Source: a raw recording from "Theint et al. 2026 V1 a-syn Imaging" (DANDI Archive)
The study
Thy1-jRGECO1a mice received alpha-synuclein pre-formed fibrils, which seed aggregates in neurons, or a control solution in primary visual cortex (V1), and were imaged awake through a cranial window over the following months, as a model of Lewy body dementia.

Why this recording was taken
To sample spontaneous activity, with the awake, head-fixed mouse in front of a black screen, 5 months after injection. The file does not say which injection this mouse had. Upper layers of V1 are filmed. The red calcium indicator jRGECO1a brightens in neurons and their processes when they fire; it does not report aggregates. Left: fluorescence, fixed contrast. Right: same field, dF/F against each pixel's 30th percentile in this clip, black 0% to white +60%; faint flickering grain is photon noise. Pixels 1.1 µm, each panel about 410 µm wide. Excerpt of 59.6 s (raw frames 1131-1730 of 3000, 10 Hz), 4 averaged per frame, so 0.4 s per frame; brief events are blurred. Sideways motion was aligned; motion in depth remains. Bleaching was not corrected. No stimulus events are listed.

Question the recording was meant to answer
Which cells or processes, if any, change in fluorescence without a visual stimulus, when, and how are these changes distributed in space and time?

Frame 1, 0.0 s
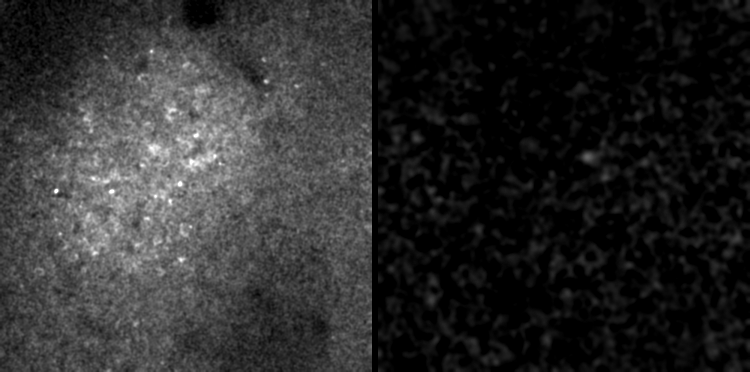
The tissue is the upper layers of V1 in an awake mouse, where excitatory neurons exchange signals through a dense felt of dendrites and axons, the neuropil. The Thy1 promoter drives jRGECO1a mainly in a subset of pyramidal cells. When such a cell spikes, calcium enters through voltage-gated channels and the indicator brightens, then fades fast: in layer 2/3 of V1 the signal halves in about 110-180 ms in Thy1-jRGECO1a lines and in about 390 ms after viral expression (PMC6181368). A 0.4 s frame therefore sums several spikes, can miss a single weak one, and a short burst may fill only one frame. With only a black screen in view, activity should come mostly from recurrent cortical input, thalamic drive and arousal or movement. Five months after injection, the question is which elements still fire, and whether alone or together; the signal cannot show aggregates.

Labelled neuropil is brightest in a central-left patch, with small bright puncta, probably dendrites, axonal swellings or lysosomal indicator, and a few faint rings that may be somata with indicator-poor nuclei. Dark gaps at the upper edge, one elongated, are probably blood vessels, which carry no indicator.

The network is near its resting level now. One compact spot at the edge of the bright patch stands modestly above baseline, with a fainter neighbour, perhaps a soma or dendrite with recent firing; elsewhere dF/F is no more than noise, with no synchronous event.

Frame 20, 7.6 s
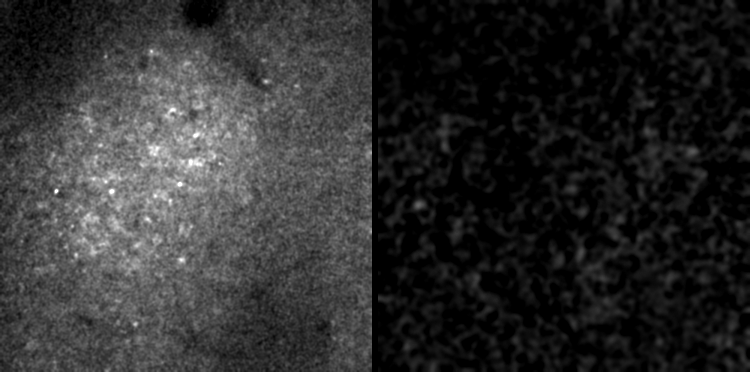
The network passes through a brief shared rise in activity, during which two neurons about 155 µm apart fire in turn, and then returns to rest. At 0.8-1.2 s the element flagged earlier at the edge of the bright patch reaches the +60% limit, while weaker spots and diffuse neuropil across the field also rise, most in the lower tissue. Its compact, roughly 10 µm size suggests a soma or thick dendrite firing a short burst, though cell type cannot be told here. It fades by 1.6 s and is at baseline by 2.0 s.

As it fades, a second cell in the lower left of the patch flares within one frame to the +60% limit at 1.6 s and declines through 2.0 and 2.4 s before it is lost at 2.8 s. This graded decay is what jRGECO1a shows after a burst.

At 2.4 s the neuropil is raised mainly over the upper and left tissue, where that cell and a second, briefer spot are lit, while the opposite lower corner is already quiet. By 4.0 s nearly everything has settled. Probably a pulse of shared input, perhaps from recurrent circuits or arousal, depolarised many processes and recruited a few cells; a shift in depth explains the changing cells and uneven neuropil less well. Afterwards only isolated faint spots appear, so firing is sparse again.

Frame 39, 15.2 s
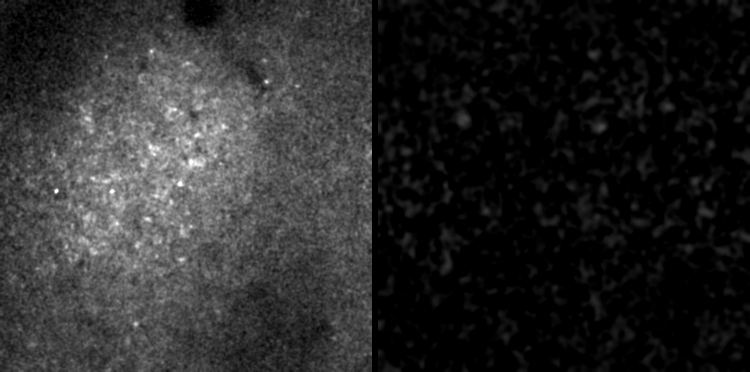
The network produces a second shared rise, then a weaker one, and settles again. At 8.8 s the neuropil is raised across most of the field, most clearly in the lower tissue, whereas the first event lingered in the upper and left tissue. One compact element inside the bright patch and another toward its lower left stand out, with weaker spots beyond the patch. All have fallen back by 10.0 s, as expected if brief firing ended and jRGECO1a released its calcium.

At 11.2 s a fainter diffuse rise returns without strong spots, suggesting weak activity spread over many processes rather than bursts in a few cells. Repeated rises with different bright elements fit intermittent shared input, probably recurrent or arousal-related, recruiting different neurons each time. Because some fine structures also change sharpness, a depth shift could contribute, especially to the diffuse part.

From 12.8 s the tissue is near baseline, and the two faint spots now barely exceed noise.

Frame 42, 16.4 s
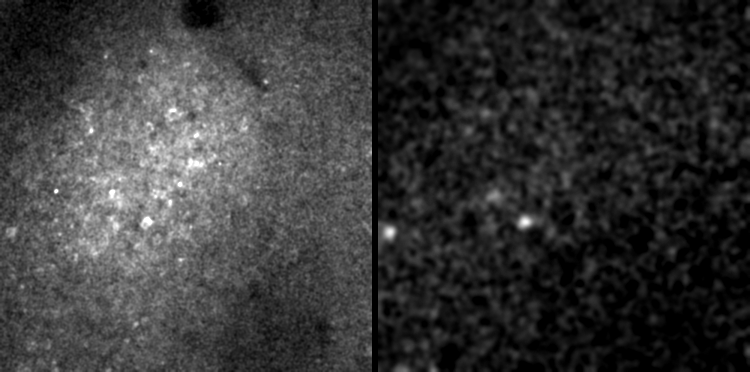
The network goes from rest into a third shared rise within about 0.4 s, and a few neurons fire strongly with it. Through 16.0 s the tissue stays near baseline, apart from slight diffuse flicker and one faint spot that does not persist. At 16.4 s two compact elements about 150 µm apart, one in the lower part of the bright patch and one at the left border, jump close to the +60% limit. A weaker one rises between them, and others at the lower border.

The element in the patch now looks like a small ring about 10 µm wide, favouring a soma with an indicator-poor nucleus over a dendrite. Neuropil rises by several percent across the upper and left tissue while the opposite lower corner stays quieter, as at 2.4 s. Shared input probably pushed a few cells past threshold together. Isolated puncta keep nearly all their contrast and the pattern of fine structure changes little, so movement in depth is not needed to explain the spots, though a small shift cannot be excluded.

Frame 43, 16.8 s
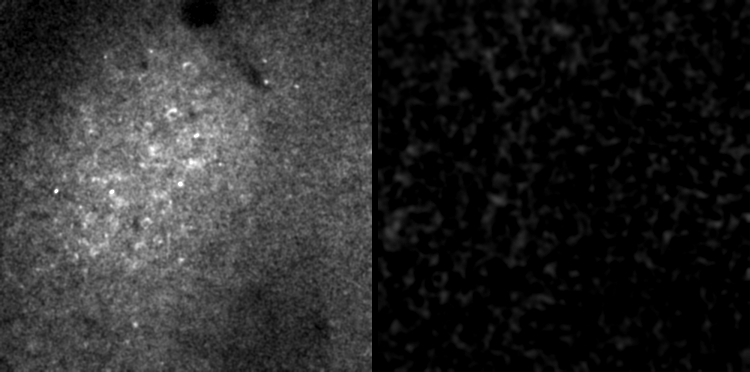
The third rise ends within one 0.4 s step, as expected if the cells fired only briefly. Both strong elements fall from near the +60% limit to about baseline, and neuropil across nearly the whole field returns to around its reference level, slightly below it in the lower right.

This speed does not argue against firing. In Thy1-jRGECO1a mice the signal halves in roughly 110-180 ms (PMC6181368), so after a burst confined to one frame only a small remnant is left in the next, close to the noise here. The ring-shaped soma in the bright patch is still there but dim, which fits a cell that has stayed in focus and lost its calcium. Isolated puncta and the elongated vessel stay in place, and the fine structure as a whole changes no more than between ordinary quiet frames.

Brief joint firing of the two cells therefore remains the simplest reading, with the neuropil falling as shared input stops. A single frame gives no decay curve, so a small movement by the awake mouse could still have added to the change.

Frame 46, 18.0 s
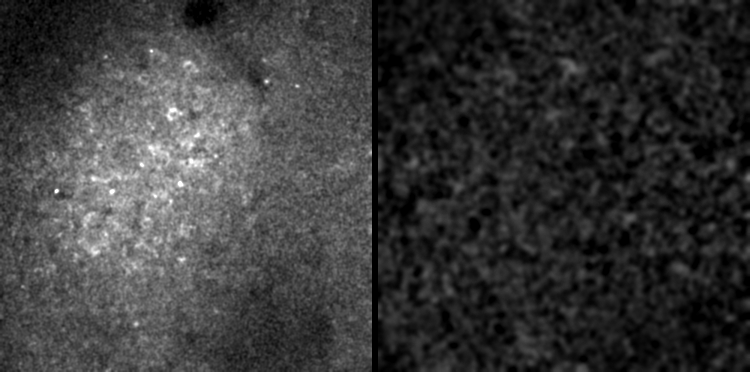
The network climbs slowly out of its low, with weak activity spread over many processes and no strongly firing cell. Neuropil signal rises step by step from 16.8 s to about 7% above reference by 18.0 s, similarly in the upper and left tissue and the lower right. Isolated puncta, which would change with the focal plane, keep their contrast, and the rings stay in place, so a build-up of weak shared input over about a second is more likely than tissue drifting in depth, though nothing here reports the input itself.

Three compact elements rise weakly at 17.6 s, two in the upper tissue and one in the lower. Two have faded by 18.0 s, but a ring-shaped element at the upper edge of the bright patch, probably a soma, remains faintly raised. Its persistence fits a little continued weak firing during the rise. The two strong elements from 16.4 s do not reappear.

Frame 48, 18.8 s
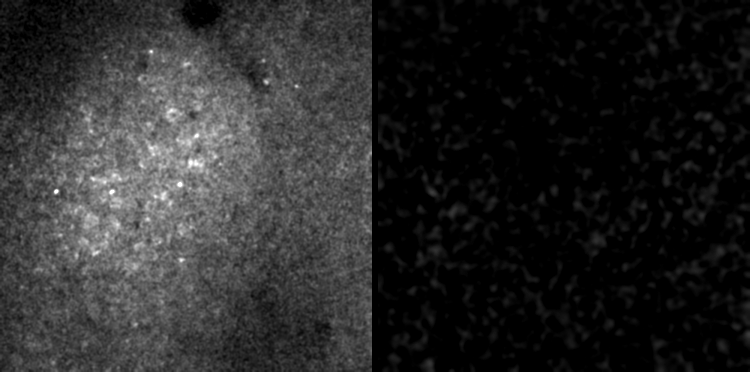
The network falls back to quiet, with no neuron firing strongly, as the weak diffuse rise of 18.0 s ends in two steps. At 18.4 s the neuropil is already falling, and the ring-shaped soma at the patch's upper edge has lost its faint signal, so at most it fired weakly. By 18.8 s the neuropil lies at or slightly below reference almost everywhere.

The reference is each point's 30th percentile, so quiet tissue is expected to dip below it about a third of the time; the low needs no movement. The ring inside the patch is dimmer along with its surroundings, but the rings, puncta and vessel otherwise keep the pattern they had at 18.0 s. Withdrawal of weak shared input from many processes is therefore the likelier cause of the drop, with jRGECO1a fast enough to follow it within 0.4-0.8 s. A small depth shift cannot be ruled out.

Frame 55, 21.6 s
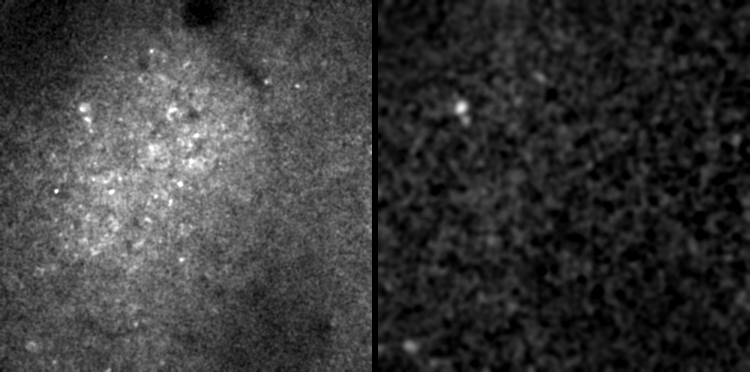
The network moves from its low back to rest, and by 21.6 s a neuron at the upper left edge of the bright patch fires, probably in a short burst. Neuropil stays at or below reference through 19.6 s, then steps up by a few percent across the whole field by 20.0 s while the fine structure stays the same, which fits weak input shared by many processes.

From 21.2 s the neuropil rises further, most in the left tissue, and by 21.6 s it is about 10% above reference around the upper left of the patch but only about half that at the right. A compact element about 10 µm wide then brightens strongly within 0.4 s. A smaller bright element about 14 µm below it rises only a little; it is a separate structure with its own bright baseline, perhaps a dendrite or a neighbouring cell. A third, ring-like element in the lower left corner, barely raised at 21.2 s, also brightens, suggesting a second soma joining.

Puncta and rings hold their places as the cells brighten, so firing with shared input is the best reading; the decay can test it.

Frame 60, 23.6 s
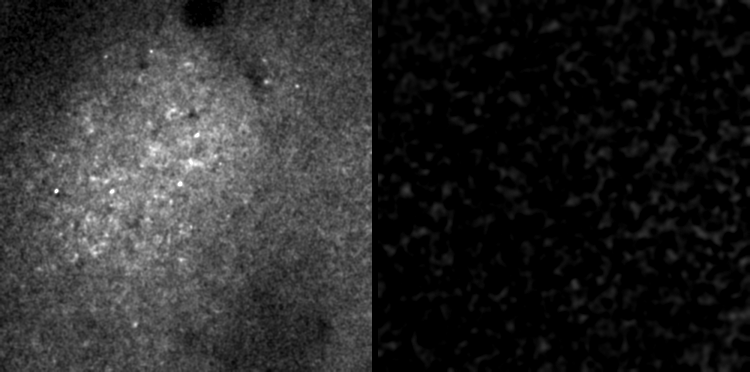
The neuron at the patch's upper left edge stops firing, and the surrounding network follows it into a quiet period. Its signal falls to about half by 22.0 s and reaches baseline by 22.4 s. This stepped decay fits jRGECO1a releasing calcium after a short burst. The possible second soma in the lower left corner is lost within one frame; its smaller signal would sink into the noise that quickly, so its firing is neither confirmed nor excluded.

Neuropil stays raised by about 7% after the burst, across most of the field at 22.0 s and most in the left and lower left tissue at 22.4 s, when several faint spots there are lit too, perhaps as shared input fades unevenly. It then drops to near reference by 22.8 s and is slightly below it at 23.6 s. Puncta, rings and the vessel keep their pattern through this drop, so reduced activity across many processes is the likelier cause, and it comes about 0.8 s after the neuron's own signal began to fall.

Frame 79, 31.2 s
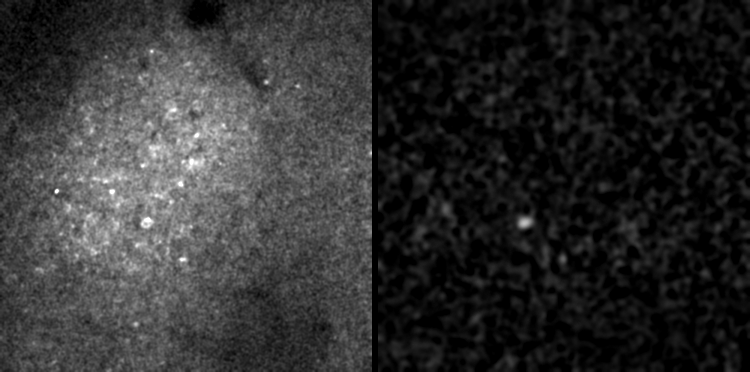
The network stays mostly quiet, with two bouts of sparse firing by single cells. At 24.8 s a compact element at the upper left edge of the bright patch brightens together with one near the patch's lower border. It is the element about 14 µm below the neuron that fired at 21.6 s, which stays dark, so a neighbouring cell or process is active this time. It peaks at 25.2 s, when a left-hand spot and neuropil over most of the field rise too, dims by 25.6 s and is lost by 26.0 s. This rise and graded fall over about a second support firing. Neuropil then flickers weakly until 28.0 s and settles by 28.8 s.

At 30.0 s neuropil rises faintly without any strong cell, so weak shared input could explain it. By 31.2 s one ring in the lower patch stands out sharply, at the place of the ring that brightened at 16.4 s. Its dark centre fits a pyramidal soma whose nucleus excludes the indicator. Nearby cells do not brighten alike and neuropil is only slightly raised, so this neuron probably fires largely on its own; its decay lies beyond this frame.

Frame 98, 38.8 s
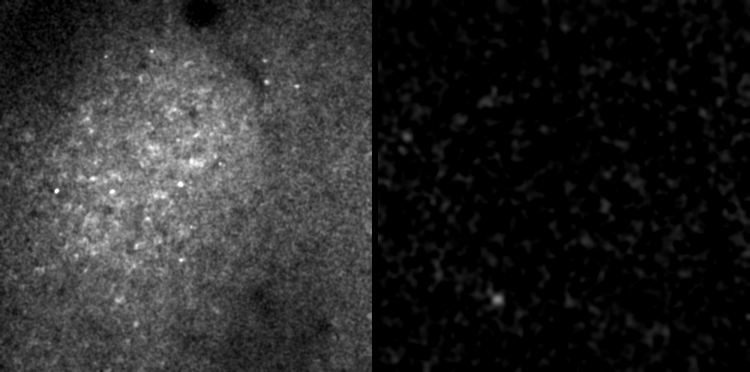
The network passes through two weak, widespread rises and then sinks into its quiet state, with little strong firing. The ring-shaped soma that stood out at 31.2 s is back near baseline by 31.6 s, while the neuropil is low. That one-step loss fits a short burst with a fast indicator, and the cell's activity was over before the tissue around it became active.

Neuropil then rises at 32.0 s, most in the upper and left tissue, eases, and rises again at 33.2 s, mainly around the upper patch, where it reaches about 11% above reference while the right edge stays near 3%. No soma is strongly lit. Such an uneven rise fits weak input spread over many local processes better than movement. It fades by 34.0 s.

At 34.4 s two compact spots in the left tissue brighten modestly, and the brighter one fades over about 0.8 s. A further diffuse rise at 36.0 s is gone by 36.4 s. An element below the patch is faintly raised at 38.4 s and clearer at 38.8 s while neuropil stays low, so one cell is probably firing alone; the rings and vessel keep their pattern.

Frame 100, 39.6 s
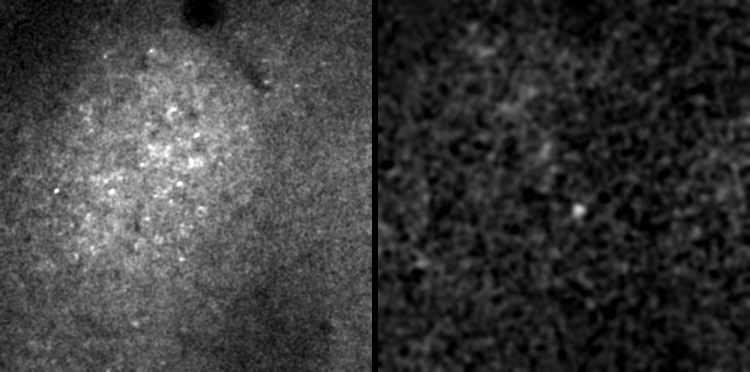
The network leaves its quiet state, and one neuron in the lower right of the bright patch probably begins to fire. Neuropil rises almost evenly across the field by 39.2 s, with no strong cell, and by 39.6 s it is most raised, by about 10%, in the upper left tissue. As it does, a compact element brightens strongly within one frame. It coincides with a small ring about 10 µm wide, so it is probably a soma; it lies nearly 60 µm from the ring that stood out at 31.2 s and is a different cell. A few elements higher in the patch and at its lower left rise only faintly, so this is not a strong joint burst.

The element below the patch that built up at 38.4-38.8 s has fallen to a faint remnant by 39.2 s, as expected from a brief calcium rise.

Some movement accompanies this moment: the fine structure departs more from its usual pattern at 39.6 s than at any other time so far, and the isolated puncta lose about a tenth of their contrast. Movement may therefore add to the diffuse rise, and the ring could partly be coming into focus. A gradual decay would favour firing.

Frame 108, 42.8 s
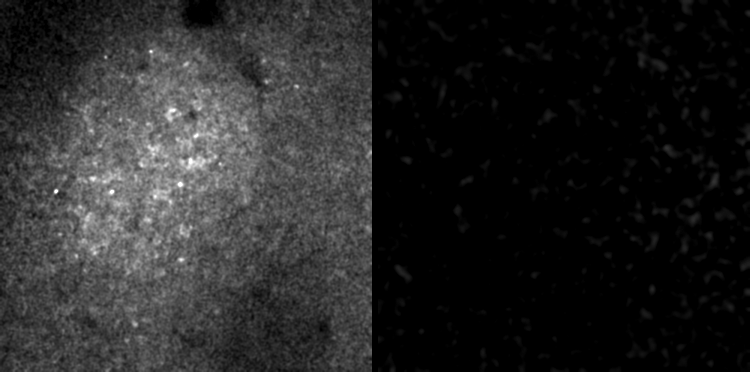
Two neurons about 140 µm apart fire strongly at nearly the same time, giving the clearest cell activity so far, on top of a neuropil level already raised by a few percent. First, the soma in the lower right of the patch dims at 40.0 and 40.4 s and is gone by 40.8 s, a graded decay that supports firing at 39.6 s, while the left-border element that lit up at 16.4 s brightens again at 40.0 s. By 40.8 s the element at the patch's right side that fired at about 1 s and another at its upper left edge have brightened. Both reach the +60% limit by 41.2 s, joined by the lower left cell that fired at 1.6 s.

The right cell is faint by 41.6 s. The upper left one is at the place that was active at 25.2 s, not the neuron of 21.6 s just above it; it stays bright and shows a thin process, clearest at 40.8 s, probably a dendrite. Only remnants remain at 42.4 s. Neuropil does not jump with the two cells but stays at about 4-6% until 42.0 s, so input shared by a small subset is plausible, though coincidence is possible.

At 42.8 s signal drops below reference almost everywhere within 0.4 s. Fine structure barely changes, so the end of shared input is a likelier cause than movement in depth.

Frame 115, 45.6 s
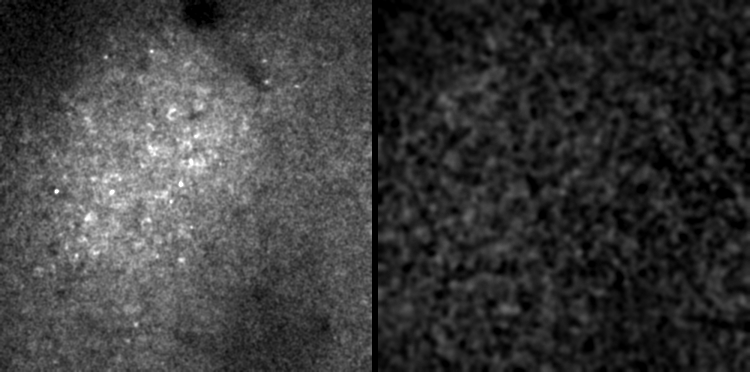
The network recovers from its low in uneven steps, with one cell firing before a diffuse rise. Signal stays below reference over most of the tissue through 43.2 s and returns first on the right at 43.6 s, then by 44.0 s in the lower right corner, while the bright patch remains low. Puncta and rings hold their pattern during this low, so reduced input is its likelier cause, and the patchy return also fits activity better than a change of focus.

At 44.0 and 44.4 s a compact element at the patch's upper left edge is bright alone, at the place that was active at 25.2 and 41.2 s. It no longer stands out by 44.8 s, which fits a brief burst by one cell while its surroundings are quiet.

Neuropil then rises at 44.8 s, mostly in the upper and left tissue, eases at 45.2 s and by 45.6 s is raised by about 6-9% in every part of the field without strongly lit cells. Weak shared input could do this. Fine structure changes somewhat more than usual in this last step, so movement may contribute.

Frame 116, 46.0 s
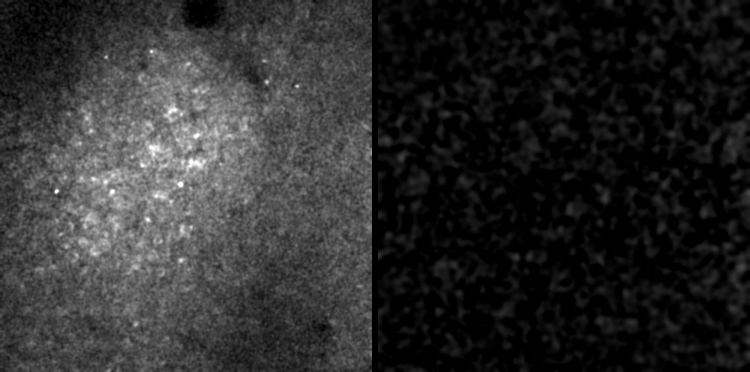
The network shows no new firing here, and the diffuse rise of 45.6 s ends within one 0.4 s step. Neuropil falls back to about reference over the whole field, and no soma stays lit, so there is no sign of a cell decaying from a burst.

The fine structure now matches its usual pattern as closely as anywhere in the recording so far: the ring in the upper patch, the puncta and the vessel are where they normally are. The drop is therefore a return to the ordinary resting picture. Either brief input to many processes has stopped, which the fast indicator could follow within 0.4 s, or the tissue has settled after a small movement at 45.6 s. The lack of any lit cell during that rise leaves these two readings open.

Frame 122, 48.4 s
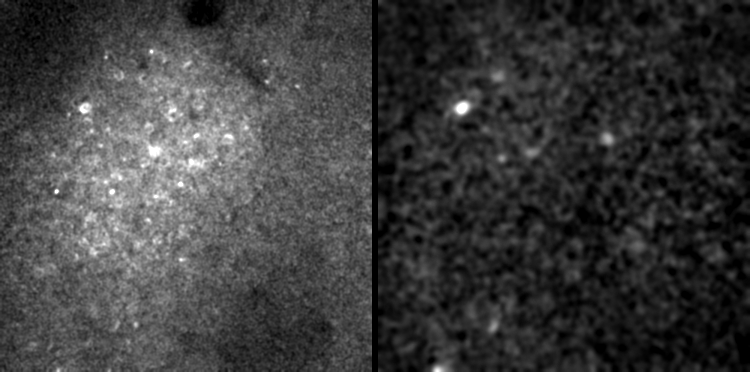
The network stays fairly quiet for about 1.6 s, then several neurons probably begin firing almost together. Neuropil flickers within a few percent of reference through 47.6 s. Faint spots at 46.4 s in the lower patch and at 47.6 s near the left border each last about one frame, but both lie at the places of the two cells that lit up at 16.4 s, so weak firing there is plausible.

At 48.0 s neuropil rises almost everywhere, while the element at the patch's upper left edge starts to brighten. By 48.4 s it is far above baseline, joined by a strong element at the lower border, a weaker one on the patch's right side and several fainter ones, including one in the patch's centre. The upper left element is now a bright ring with a dark centre, supporting a soma. It is the neuron that fired at 21.6 s; the neighbour about 14 µm below it, active at 25.2, 41.2 and 44.0 s, stays dark. The right-hand element lies about 30 µm from the cell of 41.2 s and is a different one.

Neuropil, up by about 6-11%, begins to rise with or just before the cells, which fits shared input reaching a small subset. Puncta and rings otherwise hold their pattern, so movement is not needed to explain it.

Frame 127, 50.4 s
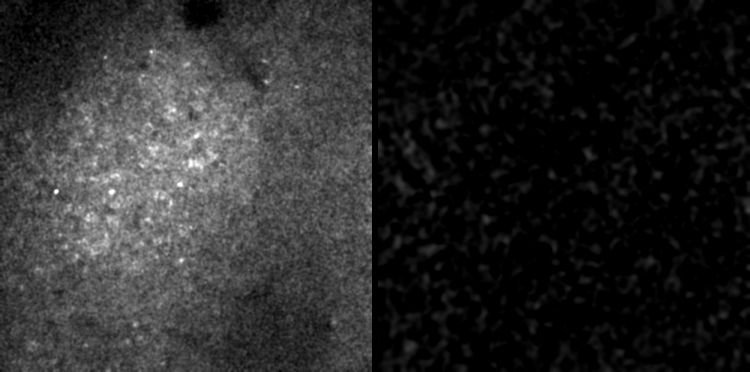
The network's joint event is over within about 0.4 s, and no neuron fires clearly for the rest of the interval. By 48.8 s the soma at the patch's upper left edge falls to about a fifth of its peak signal, and the element at the lower border also leaves a remnant, while the right-hand element and the fainter ones are lost in noise. With a half-decay of roughly 110-180 ms in Thy1-jRGECO1a mice (PMC6181368), such a remnant is what a short burst should leave one frame later, and it is gone by 49.2 s. The decay therefore supports firing at 48.0-48.4 s rather than somata leaving focus, and the fine structure shows no unusual change.

Neuropil drops to about 2% above reference at 48.8 s, recovers to 4% at 49.2 s without lit cells, then drains away and lies slightly below reference across most tissue by 50.4 s. Puncta persist through this fall, so fading weak input spread over many processes is plausible, though small depth changes remain possible.

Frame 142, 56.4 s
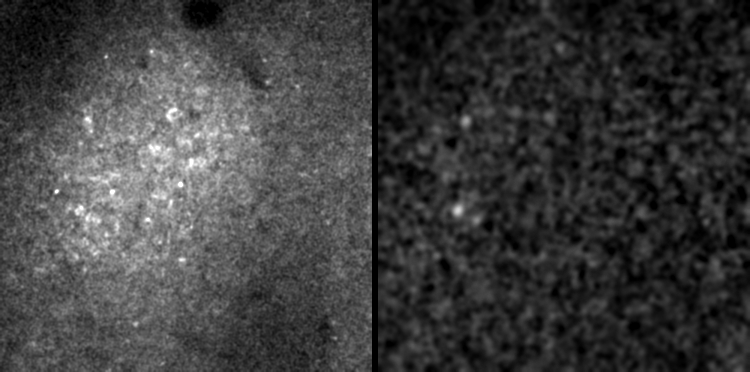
The network stays mostly quiet but for two episodes, each a diffuse rise with one clearly firing cell. Neuropil is low through 51.6 s, with one spot in the lower left corner at 50.8 s, where the ring of 21.6 s lay. At 52.4 s neuropil is up by about 6% in all parts of the field. The ring-shaped soma in the lower patch, the one that lit up at 16.4 and 31.2 s, then brightens to the +60% limit at 52.8 s, dims at 53.2 s and is lost by 53.6 s. Its graded fall in a fixed place supports a burst, begun as the surrounding neuropil was raised. The neuropil fades with it and is lowest at 54.0-54.4 s.

From near reference at 56.0 s neuropil jumps by 56.4 s to 7-10% above it across the field. A compact element in the lower left of the patch, the cell that fired at 1.6 s, brightens clearly within that step, with a fainter neighbour, and another rises weakly at the upper left edge, at the place active at 41.2 and 44.0 s. Shared input could have pushed these few cells past threshold. Fine structure changes slightly more than usual here, so movement may contribute, and a graded decay would support firing.

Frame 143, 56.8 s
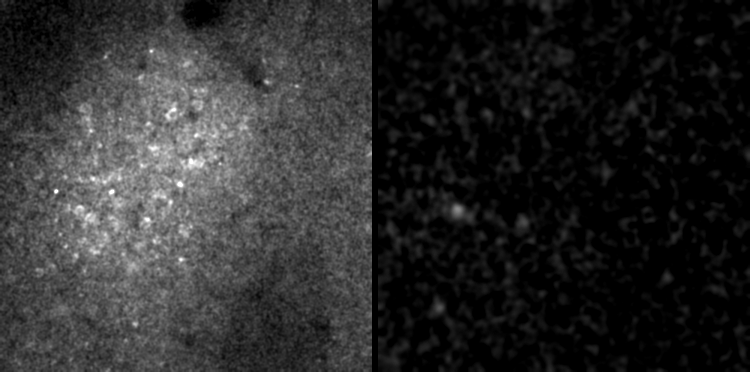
The neuron in the lower left of the bright patch probably did fire, and its calcium signal is now declining while the network around it falls quiet. Its element stays in the same place and dims by only about a third over 0.4 s, so it probably fired into this frame or late in the last one, even though neuropil drops to about reference almost everywhere. A lift common to the whole field would have fallen away with the neuropil, so this soma-sized signal is more likely its own.

The other candidates are weaker. The element at the upper left edge is gone in one step, and the fainter neighbour has nearly vanished; with an indicator this fast, small responses can disappear within a frame, so brief weak firing remains possible. The fine structure returns close to its usual pattern, which allows for a small movement at 56.4 s but also for a simple end of shared input. Two faint spots, one in the lower patch at the ring-shaped soma that fired at 52.8 s and one below it, need another frame to count as firing.

